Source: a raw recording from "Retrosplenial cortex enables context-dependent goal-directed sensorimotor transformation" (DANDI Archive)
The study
Thirsty head-fixed mice lick for water within 1 s of a 3 ms deflection of one whisker, rewarded only under one of two background noises, which alternate every 20 trials; licking after a 10 ms tone is always rewarded. The authors image the left dorsal cortex to ask how context changes activity flow from sensation to movement.

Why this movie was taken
One of many sessions, in indicator mice and calcium-insensitive controls; not chosen for its content, so it may be uneventful. Awake mouse RD049, GCaMP6f in layer 2/3 excitatory neurons (line inferred): brighter means more population calcium, but blood volume also alters brightness. One widefield dF/F panel through the skull; single cells not resolved. Anterior right, lateral up, midline along the bottom; top right corner is outside the brain and can flicker. 27.8 µm pixels, enlarged 2x; 200 frames, 0.15 s apart (15 raw frames averaged), 0-29.85 s. Each pixel's 25th percentile subtracted; scale -1.4% (black) to +5.3% (white); no haemodynamic, motion or bleaching correction. Brown noise, whisker not rewarded: 2.9 s whisker, no lick; 10.7 and 20.4 s no-stimulus trials, no lick; 27.8 s whisker, first lick ~28.1 s, no water. Other movements unlisted.

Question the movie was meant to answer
Does cortical fluorescence change around whisker deflections, no-stimulus trials and licking in the unrewarded context, and if so where and when?

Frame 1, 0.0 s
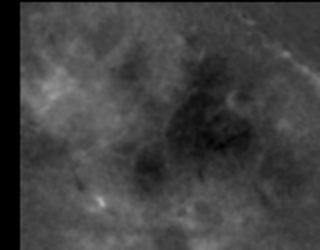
The left dorsal cortex of this awake mouse is in a quiet but uneven state 2.9 s before the first whisker deflection. Fluorescence sits near each pixel's own low baseline over most areas. It is modestly raised in posterolateral cortex and in patches along the midline, and falls below baseline in a central-to-anterior territory, probably sensorimotor cortex for limb or mouth, with a smaller low patch medial and posterior to it. These differences fit ongoing spontaneous activity or recent movement in the unrewarded brown-noise context, but one frame cannot separate them from slow blood-volume change. The thin dark streaks, and probably the small bright spot in posteromedial cortex, follow vessels rather than neurons.

The signal pools GCaMP6f in many layer 2/3 excitatory cells, whose calcium rises when they fire. In other work, a whisker deflection reaches barrel cortex through brainstem and thalamus within tens of milliseconds, then whisker motor cortex; if the mouse licks, activity spreads through frontal and orofacial motor areas. Context could alter the sensory response itself or its passage toward licking. The recording will test this with two deflections, only the second followed by licking, and two no-stimulus trials. At 0.15 s per frame, sensory and motor order may blur.

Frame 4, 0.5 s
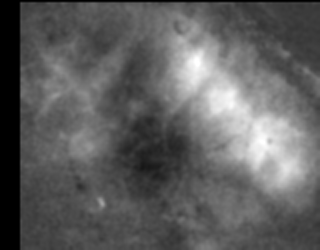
A spontaneous wave of activity sweeps into frontal and anterolateral cortex, well before any whisker deflection. Lateral cortex just anterior to the main whisker area, probably face or snout somatosensory cortex, and a medial frontal patch, probably whisker motor cortex, brighten together at about 0.15 s. The medial frontal patch then fades as activity shifts forward, and by 0.45 s a continuous band runs from anterolateral to frontal cortex, near the top of the scale.

Signal this strong rising within two or three frames fits population calcium better than blood volume, which usually changes over a second or so. Vessel landmarks stay put, so brain motion is an unlikely cause. The sequence suggests a whisker or snout movement followed by mouth or jaw movement, perhaps unlisted, though internally generated activity could look similar.

Part of the formerly low territory has joined the band and is probably orofacial. The area medial and posterior to it, probably limb or trunk cortex, stays low, and the low zone there widens, so activation is selective rather than global arousal.

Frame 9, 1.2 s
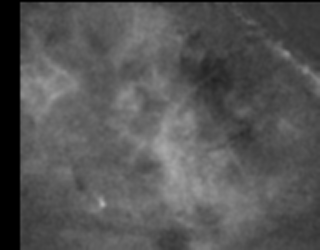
The frontal and anterolateral bout peaks and then shuts off, still well before the first deflection. After a brief dip at 0.6 s, the band surges to the top of the scale at 0.75 s, so its neurons are driven in at least two pulses, as repeated mouth or jaw movements might produce. At 0.9 s a compact patch lights up posterior to the band, where barrel cortex is expected. Self-generated whisking could explain it, but no movement is listed.

The band collapses within one frame, by 1.05 s, about as fast as GCaMP6f can decay, so firing probably stopped abruptly. The patch fades later, as a weak strip, probably spanning limb and medial frontal cortex, rises and lingers. By 1.2 s parts of the former band lie at or just below baseline. Delayed blood inflow absorbing light probably contributes, though reduced firing could too. The formerly low limb or trunk zone has recovered.

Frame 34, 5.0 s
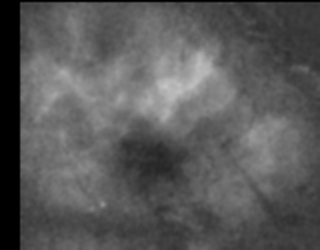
Lateral face cortex bursts spontaneously, and then the first whisker deflection, at 2.9 s, is followed by a fast response in whisker sensory cortex while mouth cortex shuts down. A lateral patch, probably face or snout somatosensory cortex, saturates the scale at 1.5-1.65 s with a medial frontal patch, then collapses after 2.1 s. From 2.4 to 2.85 s activity occupies tongue-jaw and anterior frontal cortex without a stimulus.

At 3.0 s two foci rise together in the primary and secondary whisker somatosensory areas, by about 1.8% each, more than the 1.2% joint rise at 0.9 s, and fade over about 0.5 s. Timing and paired position make whisker-evoked firing likely, though one trial cannot exclude coincidence. Whisker motor cortex gains only about 0.4%.

Tongue-jaw and frontal cortex meanwhile fall by about 3% to the bottom of the scale by 3.15 s and mostly stay there until 3.75 s. In a related task, such orofacial suppression follows whisker responses and is stronger when a no-lick response is correct (PMC8285666), which fits this no-lick trial. The drop also ends a spontaneous bout, however, as at 1.05 s. It starts too fast for blood inflow alone.

Probable limb or parietal cortex is active at 3.75 s; lateral and frontal cortex rebound at 3.9 s, and lateral cortex bursts again at 4.65 s. By 5.0 s lateral and posterior cortex are active and the limb zone is low.

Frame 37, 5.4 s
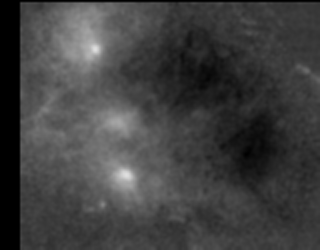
Activity leaves frontal and orofacial cortex and moves into posterior cortex as a series of brief, local bursts, with no stimulus delivered. By 5.1 s the anterolateral band and frontal patch have largely gone, while a compact patch ignites behind the band, at the expected site of barrel cortex. It nears the top of the scale at 5.3 s and is mostly gone at 5.4 s, when two smaller foci stand out: one far lateral, perhaps secondary somatosensory or auditory cortex, and one medial, probably trunk or parietal association cortex, where weaker activity began at 5.1 s.

Such focal, fast signals fit brief synchronous layer 2/3 firing better than blood flow. Spontaneous whisking, touch or internally generated activity could drive them. The frontal collapse with a posterior patch recalls 0.9-1.05 s. Barrel cortex can therefore fire strongly without a deflection, but here the secondary whisker area does not rise with it, unlike at 3.0 s.

Frontal and anterolateral cortex keep sinking below baseline through 5.4 s, from calcium clearance and reduced firing, with delayed blood inflow probably deepening the loss.

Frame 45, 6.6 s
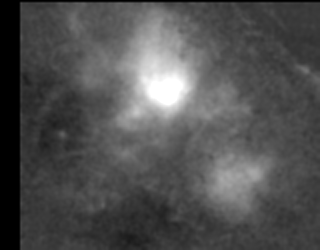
Activity swings back from posterior to lateral and frontal cortex, again without a stimulus. The posterior foci fade by 5.8 s as a deep trough opens near the earlier barrel-like patch. Reduced firing and calcium clearance probably contribute, and inflow after the 5.3 s burst may deepen it.

The rebound starts by 6.0 s in anterolateral and medial frontal patches. Anterolateral cortex becomes broadly active by 6.2 s, then activity concentrates just behind, beside the former trough, where a focus saturates the scale at 6.5 s and enlarges by 6.6 s. That sharp, local rise fits layer 2/3 firing far better than blood flow.

The focus is probably whisker or face somatosensory cortex, and the medial frontal patch whisker motor cortex. These areas are reciprocally connected in other work, so self-generated whisking or face movement could recruit both, though internal activity remains possible. The medial patch dims slightly at 6.6 s while the lateral focus persists, so the two are only loosely coupled.

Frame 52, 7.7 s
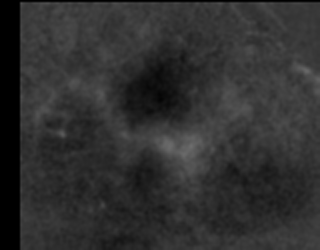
The whisker or face focus switches off and activity passes through other areas, again with no stimulus. The focus loses its saturated core within one frame, by 6.8 s, as firing stops and calcium clears; its lateral part and the medial frontal patch outlast it and fade by 6.9 s. Posterior cortex, probably visual, then brightens briefly. At 7.05 s two further foci ignite together, one at the edge of barrel cortex and a stronger one farther forward, near the border of limb and tongue-jaw cortex; a band joins them by 7.2 s. The barrel focus goes first, so activity shifts forward and weakens through 7.5 s, leaving a small central remnant at 7.7 s. Whisking combined with a limb or mouth movement could drive this, or a spontaneous travelling wave.

The former focus is near baseline at 7.4 s, then sinks to about 1% below it by 7.7 s, about a second after its peak, while the medial frontal territory darkens more weakly. This delay and spatial match favour blood inflow absorbing light, although local inhibition or reduced firing may add to it.

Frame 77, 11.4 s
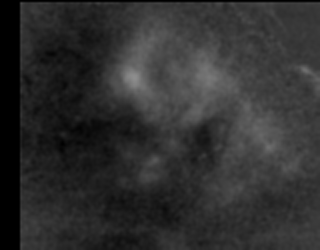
Activity passes repeatedly through face, motor and lateral cortex before the no-stimulus trial at 10.7 s, and mouth and frontal cortex fire again just after it. The secondary whisker area lights briefly at 8.4 s, then tongue-jaw and frontal cortex fire at 8.6-8.7 s. By 8.9 s weaker activity covers most areas except a midline strip; movement or an arousal shift could drive it, though slow blood-volume change may add to such a broad signal.

At 9.3 s lateral cortex, probably face or whisker somatosensory, bursts to near the top of the scale with a band reaching medial frontal cortex, another lateral and medial frontal pairing. By 9.6 s lateral and posterior cortex stay active against a sharp boundary with a depressed anterolateral zone, probably reduced firing plus delayed blood inflow.

Cortex is nearly quiet at 10.2 s. Posterior, probably visual, patches fire around the 10.7 s onset, then tongue-jaw and frontal cortex peak at 11.1-11.3 s. By 11.4 s that has faded, posterior cortex is depressed and a small lateral focus appears anterior to the whisker areas, probably in face cortex. With no deflection or lick, none of this is whisker-evoked, and the two whisker areas show no paired jump like the one at 3.0 s.

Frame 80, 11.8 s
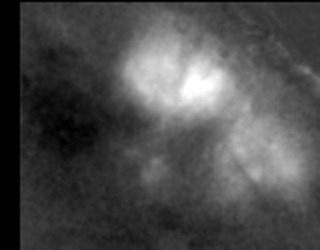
Orofacial, face and frontal cortex ignite together about a second after the no-stimulus trial began, so no deflection drove it. The anterolateral patch, probably mouth or jaw somatosensory cortex, and a frontal patch, probably motor, strengthen first, by 11.6 s, while the small lateral focus weakens. That lateral patch, probably face or snout cortex, then jumps in brightness and widens at 11.7 s, and by 11.8 s the anterolateral core saturates the scale while the frontal patch has levelled off. Barrel cortex proper stays near baseline.

The fast, patchy rise fits population calcium. Its order, with frontal and mouth areas ahead of the lateral face patch, suggests a self-initiated mouth or face movement with its sensory feedback, although internal activity could recruit the same connected areas.

Probable limb or trunk cortex stays comparatively low. Posterior cortex sinks further, about a second after its 10.8 s activity, so delayed blood inflow may add to reduced firing.

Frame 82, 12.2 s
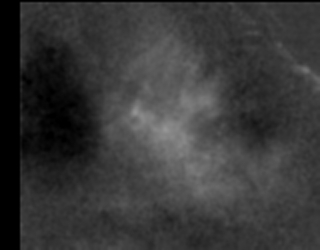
The orofacial, face and frontal bout shuts off over two frames, and weak activity moves into central cortex, probably limb and trunk areas. The anterolateral core falls from saturation to about half by 12.0 s and to about a fifth by 12.2 s, with the lateral and frontal patches. Halving in each frame is about as fast as GCaMP6f can clear, so firing probably stopped abruptly; active inhibition is possible but not needed to explain it.

As they fall, the formerly low central zone rises modestly, and by 12.2 s a strip runs from the edge of barrel cortex toward medial frontal cortex. The same order followed the bout ending at 1.05 s, suggesting a recurring sequence, perhaps face movement followed by limb or postural adjustment; internal dynamics could also produce it.

Part of frontal cortex dips below baseline within 0.3 s of its peak, early for blood inflow alone, so reduced firing probably contributes. The posterior, probably visual, trough deepens and spreads laterally, where delayed inflow after the 10.8 s activity remains plausible.

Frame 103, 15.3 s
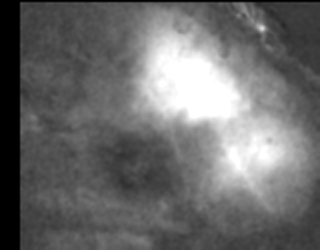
Frontal and orofacial cortex fire briefly and then shut down, limb and posterior cortex take over, and a very strong orofacial-frontal bout erupts with no stimulus delivered. A short burst in lateral and anterior frontal cortex at 12.8-12.9 s is followed by a fall of these areas to the bottom of the scale at 13.2-13.4 s. The fall comes within 0.3-0.5 s of that burst and over a second after the larger 11.8 s one, so reduced firing probably starts it and delayed blood inflow may deepen it. The posterior trough has refilled.

The probable limb and trunk zone then fires strongly, peaking at 13.7 s with a small posterolateral focus. A limb or postural movement is likely, as the anterior edge flares with it, hinting at slight motion. By 14.3 s the troughs refill and activity moves to posterior, probably visual, cortex.

From 14.9 s a lateral patch, probably face cortex, leads, and by 15.3 s it and tongue-jaw cortex saturate broadly alongside a frontal, probably motor, patch. Self-initiated mouth or face movement is likely, so this pattern does not require a stimulus. The limb zone dips about 1.5 s after its own activity.

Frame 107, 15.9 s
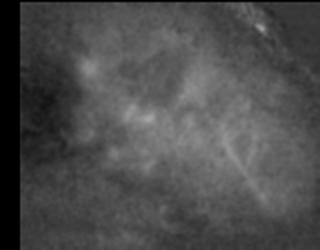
The orofacial-frontal bout ends in two steps, and weak activity moves into central and posterolateral cortex, again with no stimulus delivered. The anterolateral core loses most of its saturation by 15.5 s, then its anterior part, probably mouth or jaw cortex, and the frontal patch brighten again together at 15.6 s before both collapse by 15.8 s. A second, smaller pulse shared by probable sensory and motor areas fits repeated mouth or jaw movements, as at 0.75 s, though internally generated bursts remain possible.

As the bout fades, small foci emerge just behind the former core from 15.6 s, joined by a posterolateral one at 15.9 s, while the dip in probable limb or trunk cortex largely refills. This resembles the sequel to the bouts ending at 1.05 and 12.0 s, strengthening the idea of a recurring sequence. Far posterior, probably visual, cortex sinks to the bottom of the scale about 1.5 s after its 14.3 s activity, so delayed blood inflow probably adds to reduced firing.

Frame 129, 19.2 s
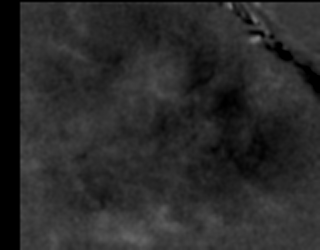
Frontal and anterolateral cortex go through another trough, then a longer bout than before, again with no stimulus delivered. By 16.5 s the former anterolateral core sinks toward the bottom of the scale, about 1.2 s after its 15.3 s peak, fitting delayed blood inflow plus reduced firing. Posterior, probably visual, cortex meanwhile refills with modest activity.

At 17.1-17.3 s a focus lights up at the secondary whisker somatosensory area, alone, without a matching rise in primary whisker cortex. By 17.6 s an oblique anterolateral-to-central band, probably mouth and limb somatosensory cortex, is strongly active alongside a frontal, probably motor, patch, and activity has spread to most of the hemisphere by 17.9 s. It weakens by 18.3 s, then mouth and frontal cortex fire a second pulse at 18.5 s, so firing is renewed. A sustained or repeated face and body movement is likely: the dark streak along the anterior edge appears with the bout, hinting at slight motion that could also sharpen vessel borders. Arousal remains possible.

By 18.9 s frontal cortex is already at baseline while central cortex lingers, and by 19.2 s most of the hemisphere is low, with frontal and anterolateral areas below baseline, except weak midline posterior patches.

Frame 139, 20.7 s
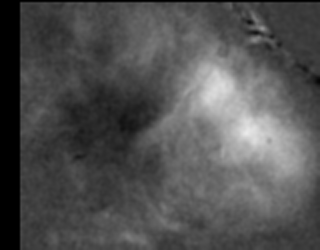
Cortex leaves its suppressed state with a sequence of activations that begins before the 20.4 s no-stimulus trial. Frontal and anterolateral areas first sink to the bottom of the scale at 19.5 s, while posterior cortex and a small barrel-like focus are active. Frontal cortex partly refills by the next frame, too fast for blood flow alone, so firing probably resumed.

By 20.0 s a broad lateral patch, probably whisker or face somatosensory cortex, lights up with a medial frontal patch, possibly whisker motor cortex. Self-generated whisking could recruit both. Activity then concentrates in frontal cortex at 20.3 s and drops back by 20.4 s, leaving weaker lateral and medial frontal activity.

At 20.7 s anterolateral and frontal cortex, probably face sensory and motor areas, fire strongly together, about 0.3 s after trial onset, as barrel cortex falls. With no deflection or lick, this timing is probably coincidental, showing that a post-onset frontal or face rise alone is not whisker-evoked. Central-to-posterior cortex stays low.

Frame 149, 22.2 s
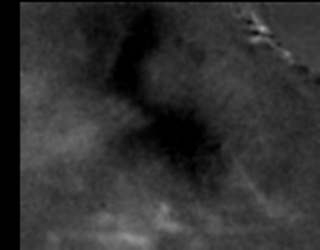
The face-motor bout ends and activity passes to central cortex, probably limb and trunk areas, again with no deflection or lick. By 21.0 s the anterolateral and frontal foci have dissolved into weak activity across much of the hemisphere, which fades further by 21.1 s. At 21.3-21.5 s the central zone fires strongly, with a tongue toward medial frontal cortex and a separate posterolateral arc, while anterolateral cortex sinks. This is the clearest repeat of the sequence seen after 1.05, 12.0 and 15.8 s; a limb or postural adjustment after face movement is likely, though internal dynamics remain possible.

The central burst is largely gone by 21.8 s, as a deep trough opens across the primary and secondary whisker areas within about 0.3 s, quickly enough to suggest reduced firing. By 22.2 s the former central focus is itself near the bottom of the scale, 0.7 s after its peak, while anterolateral cortex recovers. It falls steadily throughout, by about 5.5%, so calcium clearance probably accounts for the first part and blood inflow, reduced firing or inhibition for the continued fall below baseline.

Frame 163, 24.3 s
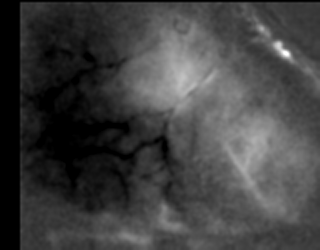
Probable limb and trunk cortex fires strongly again, and blood vessels over posterior cortex then respond, with no stimulus delivered. The central trough persists at 22.5 s, but by 22.9 s a saturated focus spans central to posteromedial cortex, with a separate posterolateral patch. A body movement could drive this, as the anterior edge flares at the same time, hinting at slight motion. The burst breaks into smaller foci by 23.6 s.

From 23.6 s a branching vessel network darkens, then thickens through 24.3 s as surrounding posterior cortex sinks, about 0.7–1.4 s after the burst was first seen. This is probably dilation, with haemoglobin absorbing more light; slight motion may sharpen the vessel borders. It is the clearest support yet for blood inflow shaping the delayed troughs, though the earlier ones lacked such vessel patterns.

Anterolateral and frontal cortex, probably face sensory and motor, rise moderately by 24.0 s. Here limb activity precedes face activity, so the earlier face-then-limb sequence is not fixed.

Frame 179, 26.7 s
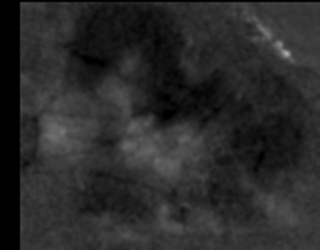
Face sensory and motor cortex complete one strong bout, then whisker, face and frontal areas fire briefly again, all before the 27.8 s deflection. Anterolateral and frontal cortex peak together at 24.8 s. A focus flashes in barrel cortex at 25.2 s as that bout wanes, and broad weaker activity reaches central and posterior midline cortex by 25.5 s. After a lull at 25.9 s with the small barrel focus still visible, a more anterior lateral focus, probably face cortex, fires strongly at 26.1 s, the barrel focus strengthens at 26.3 s with a band toward medial frontal cortex, and activity passes to central cortex by 26.4 s. Self-generated face movement and whisking are likely, though internal dynamics could do this.

By 26.7 s anterolateral and frontal cortex fall toward the bottom of the scale, with weak activity left in central, probably limb, and posterior cortex. That 0.4 s collapse points to firing stopping, with blood inflow after the 24.8 s peak probably deepening it.

Central vessels dark at 24.3 s turn bright by 25.5 s, and the anterolateral vessel shows paired light and dark edges, so slight motion as well as changing blood volume probably shapes the vessel pattern.

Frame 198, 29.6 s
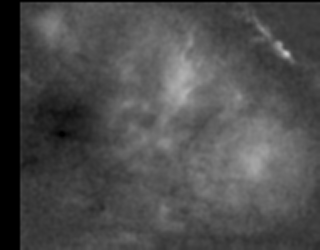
The second deflection, at 27.8 s, is probably followed by a weaker response in whisker sensory cortex, and the lick that comes next brings no immediate rise in mouth cortex. Face and frontal territories sink until 27.2 s; a small tongue-jaw and frontal bout begins by 27.3 s and is still present as the whisker moves, so the mouse may already have been moving its mouth.

At 27.9 s primary and secondary whisker cortex rise together, by about 1.0 and 0.6%, in a pattern like that at 3.0 s, while tongue-jaw and frontal cortex decline. The rise is over within about 0.5 s. Both areas were already recovering from a trough, so it is less certain than the first response. Whisker motor cortex stays below baseline.

Through the first lick, near 28.1 s, tongue-jaw and frontal cortex remain at or below baseline. Neurons outside layer 2/3 or subcortical circuits may have been enough for it, or a brief local signal may be averaged away. Posterior and trunk foci fire at 28.8-29.0 s, then barrel cortex with an arc of neighbouring patches at 29.1-29.3 s, perhaps during whisking. Face and frontal activity becomes broad only at 29.6 s, about 1.5 s after the lick. Continued licking or face movement could drive it, but similar lick-free bouts occurred at 11.8, 15.3 and 20.7 s. Posterior cortex becomes a trough, which fits reduced firing plus blood inflow.

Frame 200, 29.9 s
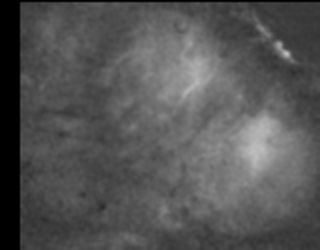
Frontal and face cortex stay active together as the recording ends, about 1.8 s after the lick, while posterior cortex comes out of its trough. The frontal, probably motor, patch strengthens and extends laterally by 29.7 s, then holds. The anterolateral, probably face sensory, activity broadens and its centre shifts slightly forward, as the far posterolateral patch fades. Continued licking or another face movement could keep both areas firing, though only the first lick is listed and spontaneous bouts looked similar.

The posterior, probably visual, trough refills by about 1.5% within 0.3 s, leaving narrow dark streaks that probably follow vessels. Tissue recovery this fast fits renewed firing better than blood draining away, so blood inflow probably contributed less to this trough than its depth suggests.

Overall, fluorescence changed around every trial, but similar face, frontal and limb bouts arose without stimuli. What sets the deflections apart is a prompt joint rise in primary and secondary whisker cortex, clear at 3.0 s and weaker at 27.9 s; no lick-specific response can be isolated.

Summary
Layer 2/3 excitatory neurons in connected sensory and motor areas fire in brief shared bouts, reported by pooled GCaMP6f, while blood volume probably shapes the slower dips. From an uneven but quiet start (0.0 s), activity kept moving between territories without needing a stimulus. Tongue-jaw and frontal cortex fired strongly at 0.75, 8.7, 11.8, 15.3, 17.6, 20.7 and 24.8 s. A more lateral area, probably face or snout somatosensory cortex, saturated or nearly so at 1.5, 4.65, 6.5-6.6 and 9.3 s with a medial frontal patch, possibly whisker motor cortex. Central, probably limb and trunk, cortex fired at 13.7, 21.5 and 22.9 s, and areas that had fired often fell below baseline within about a second. On this background, the first deflection was followed by a prompt rise in primary and secondary whisker cortex (3.0 s) and a deep trough in tongue-jaw and frontal cortex (3.15-3.75 s); the second by a weaker whisker-area rise (27.9 s). Unlisted movements probably drove many bouts, but internal dynamics remain possible.

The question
Partly yes. After the 2.9 s deflection both whisker somatosensory areas rose by about 1.8% in the first frame, the largest joint rise in the recording, and faded over about 0.5 s; whisker motor cortex barely changed and no lick followed. Around the 27.8 s deflection the same areas rose by about 1.0 and 0.6%, less securely because they were already recovering from a trough. No such paired jump followed the no-stimulus trials at 10.7 and 20.4 s. Similar joint rises occur in other indicator mice after deflections, but not in the one calcium-insensitive control recording. Other changes are not tied to events: face and frontal bouts followed no-stimulus trials (11.1-11.8, 20.7 s), tongue-jaw and frontal cortex stayed at or below baseline at the first lick (28.1 s), and their later activity (29.6-29.9 s) is not specific to licking. Two deflections without a rewarded comparison cannot show the effect of context.

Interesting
1. Tongue-jaw and frontal cortex plunge just after the first deflection (3.15 s). Similar suppression after whisker responses is known in a delayed-licking task, stronger when a no-lick response is correct (PMC8285666), so it could help withhold licking here. It could also be the end of a spontaneous bout, as at 1.05 and 19.5 s. Confidence is high that the fall is real and too fast for blood alone, low that the whisker caused it. Average many no-lick deflections and no-stimulus trials matched for prior activity, and compare contexts.

2. Face-motor bouts often hand over to central cortex (1.05, 12.0-12.2, 15.8, 21.5 s). Across the recording, limb-area activity follows tongue-jaw activity by about 0.3 s more closely than time-shifted data predict. This could be face movement followed by postural adjustment, or an internal sequence. Confidence is moderate that it recurs and low on its cause, since limb activity led at 22.9-24.0 s. Test it across sessions with face and body video.

3. Troughs often match earlier bursts, as at 7.7 and 22.2 s. Blood inflow could absorb light: the calcium-insensitive control shows troughs of about 2% and branching dark vessels, but its mapped areas fall by no more than about 1% in 0.15 s. Faster plunges, as at 3.15 s, need calcium clearance or reduced firing. Confidence in a mixture is moderate. Measure haemoglobin reflectance alongside GCaMP.

